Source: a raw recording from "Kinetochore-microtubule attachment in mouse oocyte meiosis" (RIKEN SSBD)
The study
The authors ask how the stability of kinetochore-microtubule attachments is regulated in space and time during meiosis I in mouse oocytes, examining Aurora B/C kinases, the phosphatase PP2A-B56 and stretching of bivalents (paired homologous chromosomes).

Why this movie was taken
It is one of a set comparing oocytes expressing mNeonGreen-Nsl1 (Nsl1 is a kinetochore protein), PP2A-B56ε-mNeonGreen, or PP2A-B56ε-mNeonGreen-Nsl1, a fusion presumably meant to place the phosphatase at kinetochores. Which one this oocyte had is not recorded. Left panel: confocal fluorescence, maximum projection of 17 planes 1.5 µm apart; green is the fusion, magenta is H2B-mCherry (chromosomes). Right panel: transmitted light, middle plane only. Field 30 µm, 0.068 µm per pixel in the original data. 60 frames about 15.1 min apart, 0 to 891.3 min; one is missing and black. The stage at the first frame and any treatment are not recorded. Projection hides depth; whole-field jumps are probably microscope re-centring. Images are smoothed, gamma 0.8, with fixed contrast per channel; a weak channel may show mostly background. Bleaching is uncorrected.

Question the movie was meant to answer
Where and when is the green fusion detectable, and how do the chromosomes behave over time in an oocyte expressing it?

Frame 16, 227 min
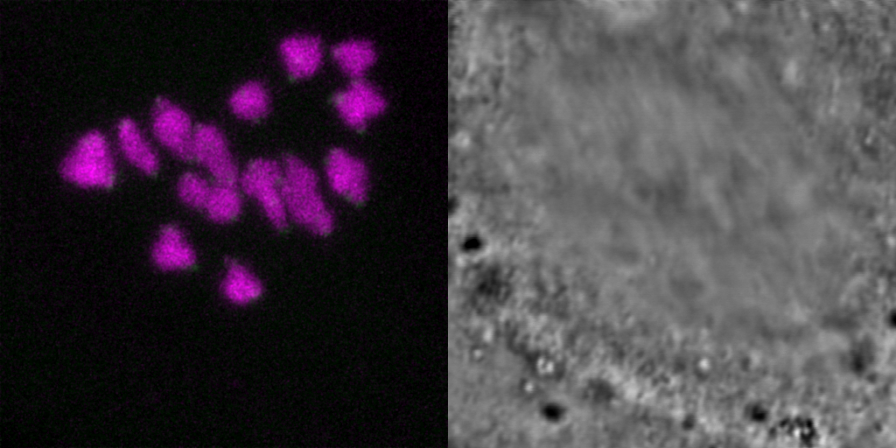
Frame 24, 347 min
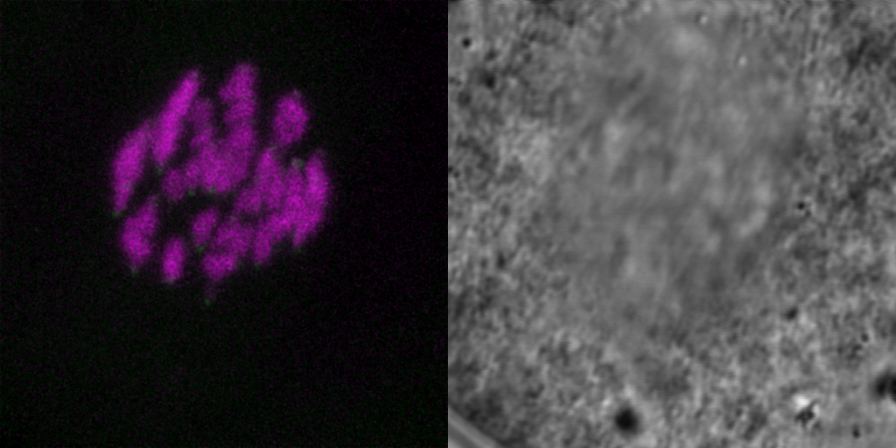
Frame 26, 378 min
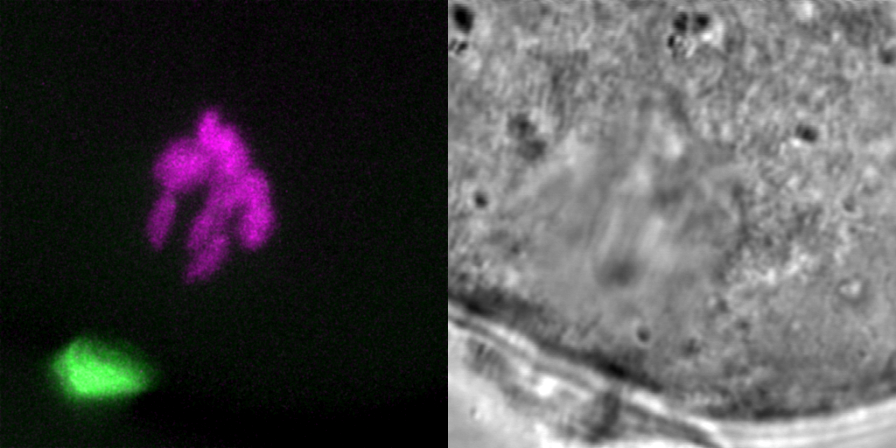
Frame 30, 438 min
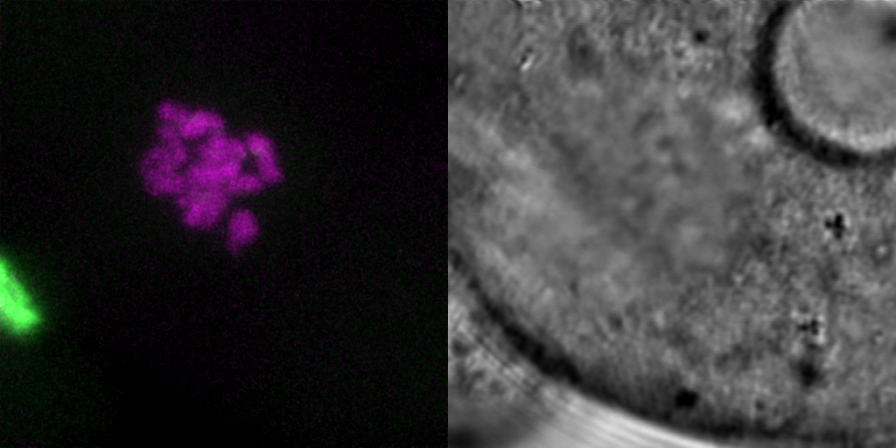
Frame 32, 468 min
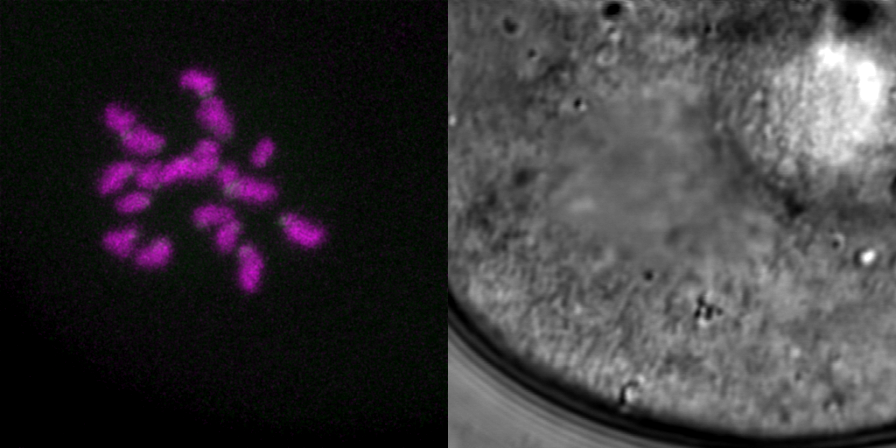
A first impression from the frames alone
The fusion shifts abruptly from faint kinetochore foci to an intense central spindle-like band at anaphase I. No comparable extra-kinetochore structure is visible through 347 min. At 363 min (note 7) the fusion forms a band about 15 µm long, condensed at 378 min into a mass far brighter than any kinetochore. Kinetochore foci weaken in the same interval. An Nsl1 reporter alone is not expected to concentrate at a central spindle, whereas B56 interaction with central spindle proteins is known in somatic cells. Recruitment of a PP2A-B56-containing fusion as Cdk1 falls is therefore the most informative reading. Microtubules are unlabelled and the mass exceeds the display range, so identity and amount are inferred.

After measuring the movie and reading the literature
Phosphatase-type marker gathers between dividing egg chromosomes
In three of four filmed mouse eggs a fluorescent protein that probably, but not certainly, carries the phosphatase subunit B56 suddenly gathers in a bright mass between the two chromosome sets as they separate for the first time, while the one egg without it looks like the phosphatase-free control.

What cannot be tested comes first: no oocyte's construct is recorded, microtubules are unlabelled, and no perturbation is available. Cause and mechanism are therefore untested.

At anaphase I a mouse oocyte builds a central spindle between the two chromosome sets, later squeezed into the midbody joining oocyte and polar body. The first reader saw the green fusion appear there abruptly, which is correct. Through 347 min nothing green stands out away from chromosomes (33-60 on a linearised scale in frames 18-24); at 363 min a 15.1 x 3.1 µm band reaches 633, and at 378 min it is a 7.6 x 5.2 µm mass, partly clipped. It lies between the retained set and fragments on the polar-body side.

A mass appears in 3 of 4 oocytes. L7, filmed every 5 min, shows separating sets with no plate, a beaded plate midway between them, a solid plate, then a shorter plug on the division boundary. L11 repeats this within 20 min. This is the geometry of a midzone becoming a midbody. L3 has clear kinetochore foci and completes anaphase, but its gap profile is flat at about 10 against foci of about 101, and no mass is seen later.

Those three file names list Nsl1 alone and B56e-Nsl1. The simplest assignment makes L3 the Nsl1 control (n = 1) and the others B56 fusions (n = 2), so the signal would follow B56. This is inference, and partly circular. Earlier bivalent stretching in L7 and L11, judged by eye, supports it. The main oocyte may carry B56ε without Nsl1.

Several measurements cut against a stronger reading. Kinetochore dimming (about 70 to 15-21, recovering to 47) occurs in 4 of 4 movies, including L3 without a mass, so it is not evidence that the kinetochore pool moves. The mass's red component is a fixed quarter of green in the main movie, unlike L11, which keeps autofluorescence formally open there. In L7 and L11 protruding kinetochores already give high off-chromosome values before anaphase, so those two cases rest on shape and position. L3 has untraced off-chromosome values up to 145.

Projection hides the object's depth and shape, and smoothing and gamma alter sizes and ratios, but neither creates a mass absent one frame earlier.

The nearest paper opened, PMC7787666, reports B56 on the anaphase I central spindle of C. elegans oocytes; a review proposes the same kinetochore-to-midzone handover. The source abstract concerns kinetochores only, and the full paper was unavailable. What may remain new is the mouse oocyte, B56ε, and occurrence despite fusion to Nsl1, all conditional on the inferred constructs.

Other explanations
1. Nsl1 itself goes to the midzone: about 0.1. Against: absent in L3, whose kinetochores are clearly labelled. For: L3's identity is inferred and it is one oocyte.
2. Midzone trapping of any strongly expressed reporter: about 0.1. L3 argues against this only if expression is comparable; raw levels are unavailable because contrast is set per movie.
3. Autofluorescence, aggregate or debris at the polar-body cleft: about 0.05. For: the main movie's mass is visible in red at a fixed ratio to green. Against: L7 shows a plate assembling inside the spindle between the sets, L11 repeats it with a much smaller red share, L3 lacks it.
4. The kinetochore pool physically moves to the midzone: cannot tell, no positive support. Foci dim in 4 of 4 movies including L3, where no mass forms.
5. Projection, averaging or display artefact: below 0.02. Maximum projection can add depth overlap and hides whether the structure is plate, ring or rod, and smoothing and gamma alter size and ratios. It cannot create a bright object absent in the frame before under the same fixed contrast. Projection could hide little in L3, since a maximum projection keeps bright objects within its 17 planes, but planes outside the stack are lost.

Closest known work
Nearest opened: PMC7787666 (passages). C. elegans oocytes; tagged B56 subunits PPTR-1 and PPTR-2 and the PP2A scaffold concentrate on the central spindle in anaphase I; B56 localisation there depends on the BUB-1 LxxIxE motif. Same: B56, female meiosis I, anaphase central spindle. Differs: worm, endogenous tags, other isoforms. Left as possibly new: mouse oocyte, B56ε, continuation into the polar-body midbody, and occurrence despite fusion to Nsl1, all conditional on the inferred constructs.
PMC4274259 (Bastos et al. 2014; could not be opened; title and citing text only, via PMC7108865, opened passages): KIF4A and PP2A-B56 act together at the anaphase central spindle. Same: place and stage. Differs: not oocytes (somatic setting from general knowledge).
PMC12357305 (opened, passages): review proposing that B56 is held at kinetochores by BubR1 and redirected to KIF4A at the central spindle in anaphase; nearly the first reader's idea.
PMC7072534 (opened, passages): review of PP2A-B56 in mouse oocyte meiosis I; the passages returned mention no midzone pool.
PMC5268449 (opened, passages): Kif4 in mouse oocytes associates with microtubules and kinetochores; no B56 result seen.
PMC6398977 (opened, passages): B56 isoforms at centromeres and kinetochores; no midzone localisation passage returned.

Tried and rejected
A first segmentation merged kinetochores with the mass in L7 and L11 and misread foci in some frames; replaced by one that excludes the mass. The off-chromosome maximum was dropped as the discriminator for L7 because kinetochores already reach similar values before anaphase. Comparing absolute green between movies was rejected because contrast is per movie. Kinetochore dimming as evidence of redistribution was rejected because L3 dims too. Colour alone was rejected as proof or disproof of autofluorescence because red gain also differs. A first run of the corrected script failed after the colour measurements.

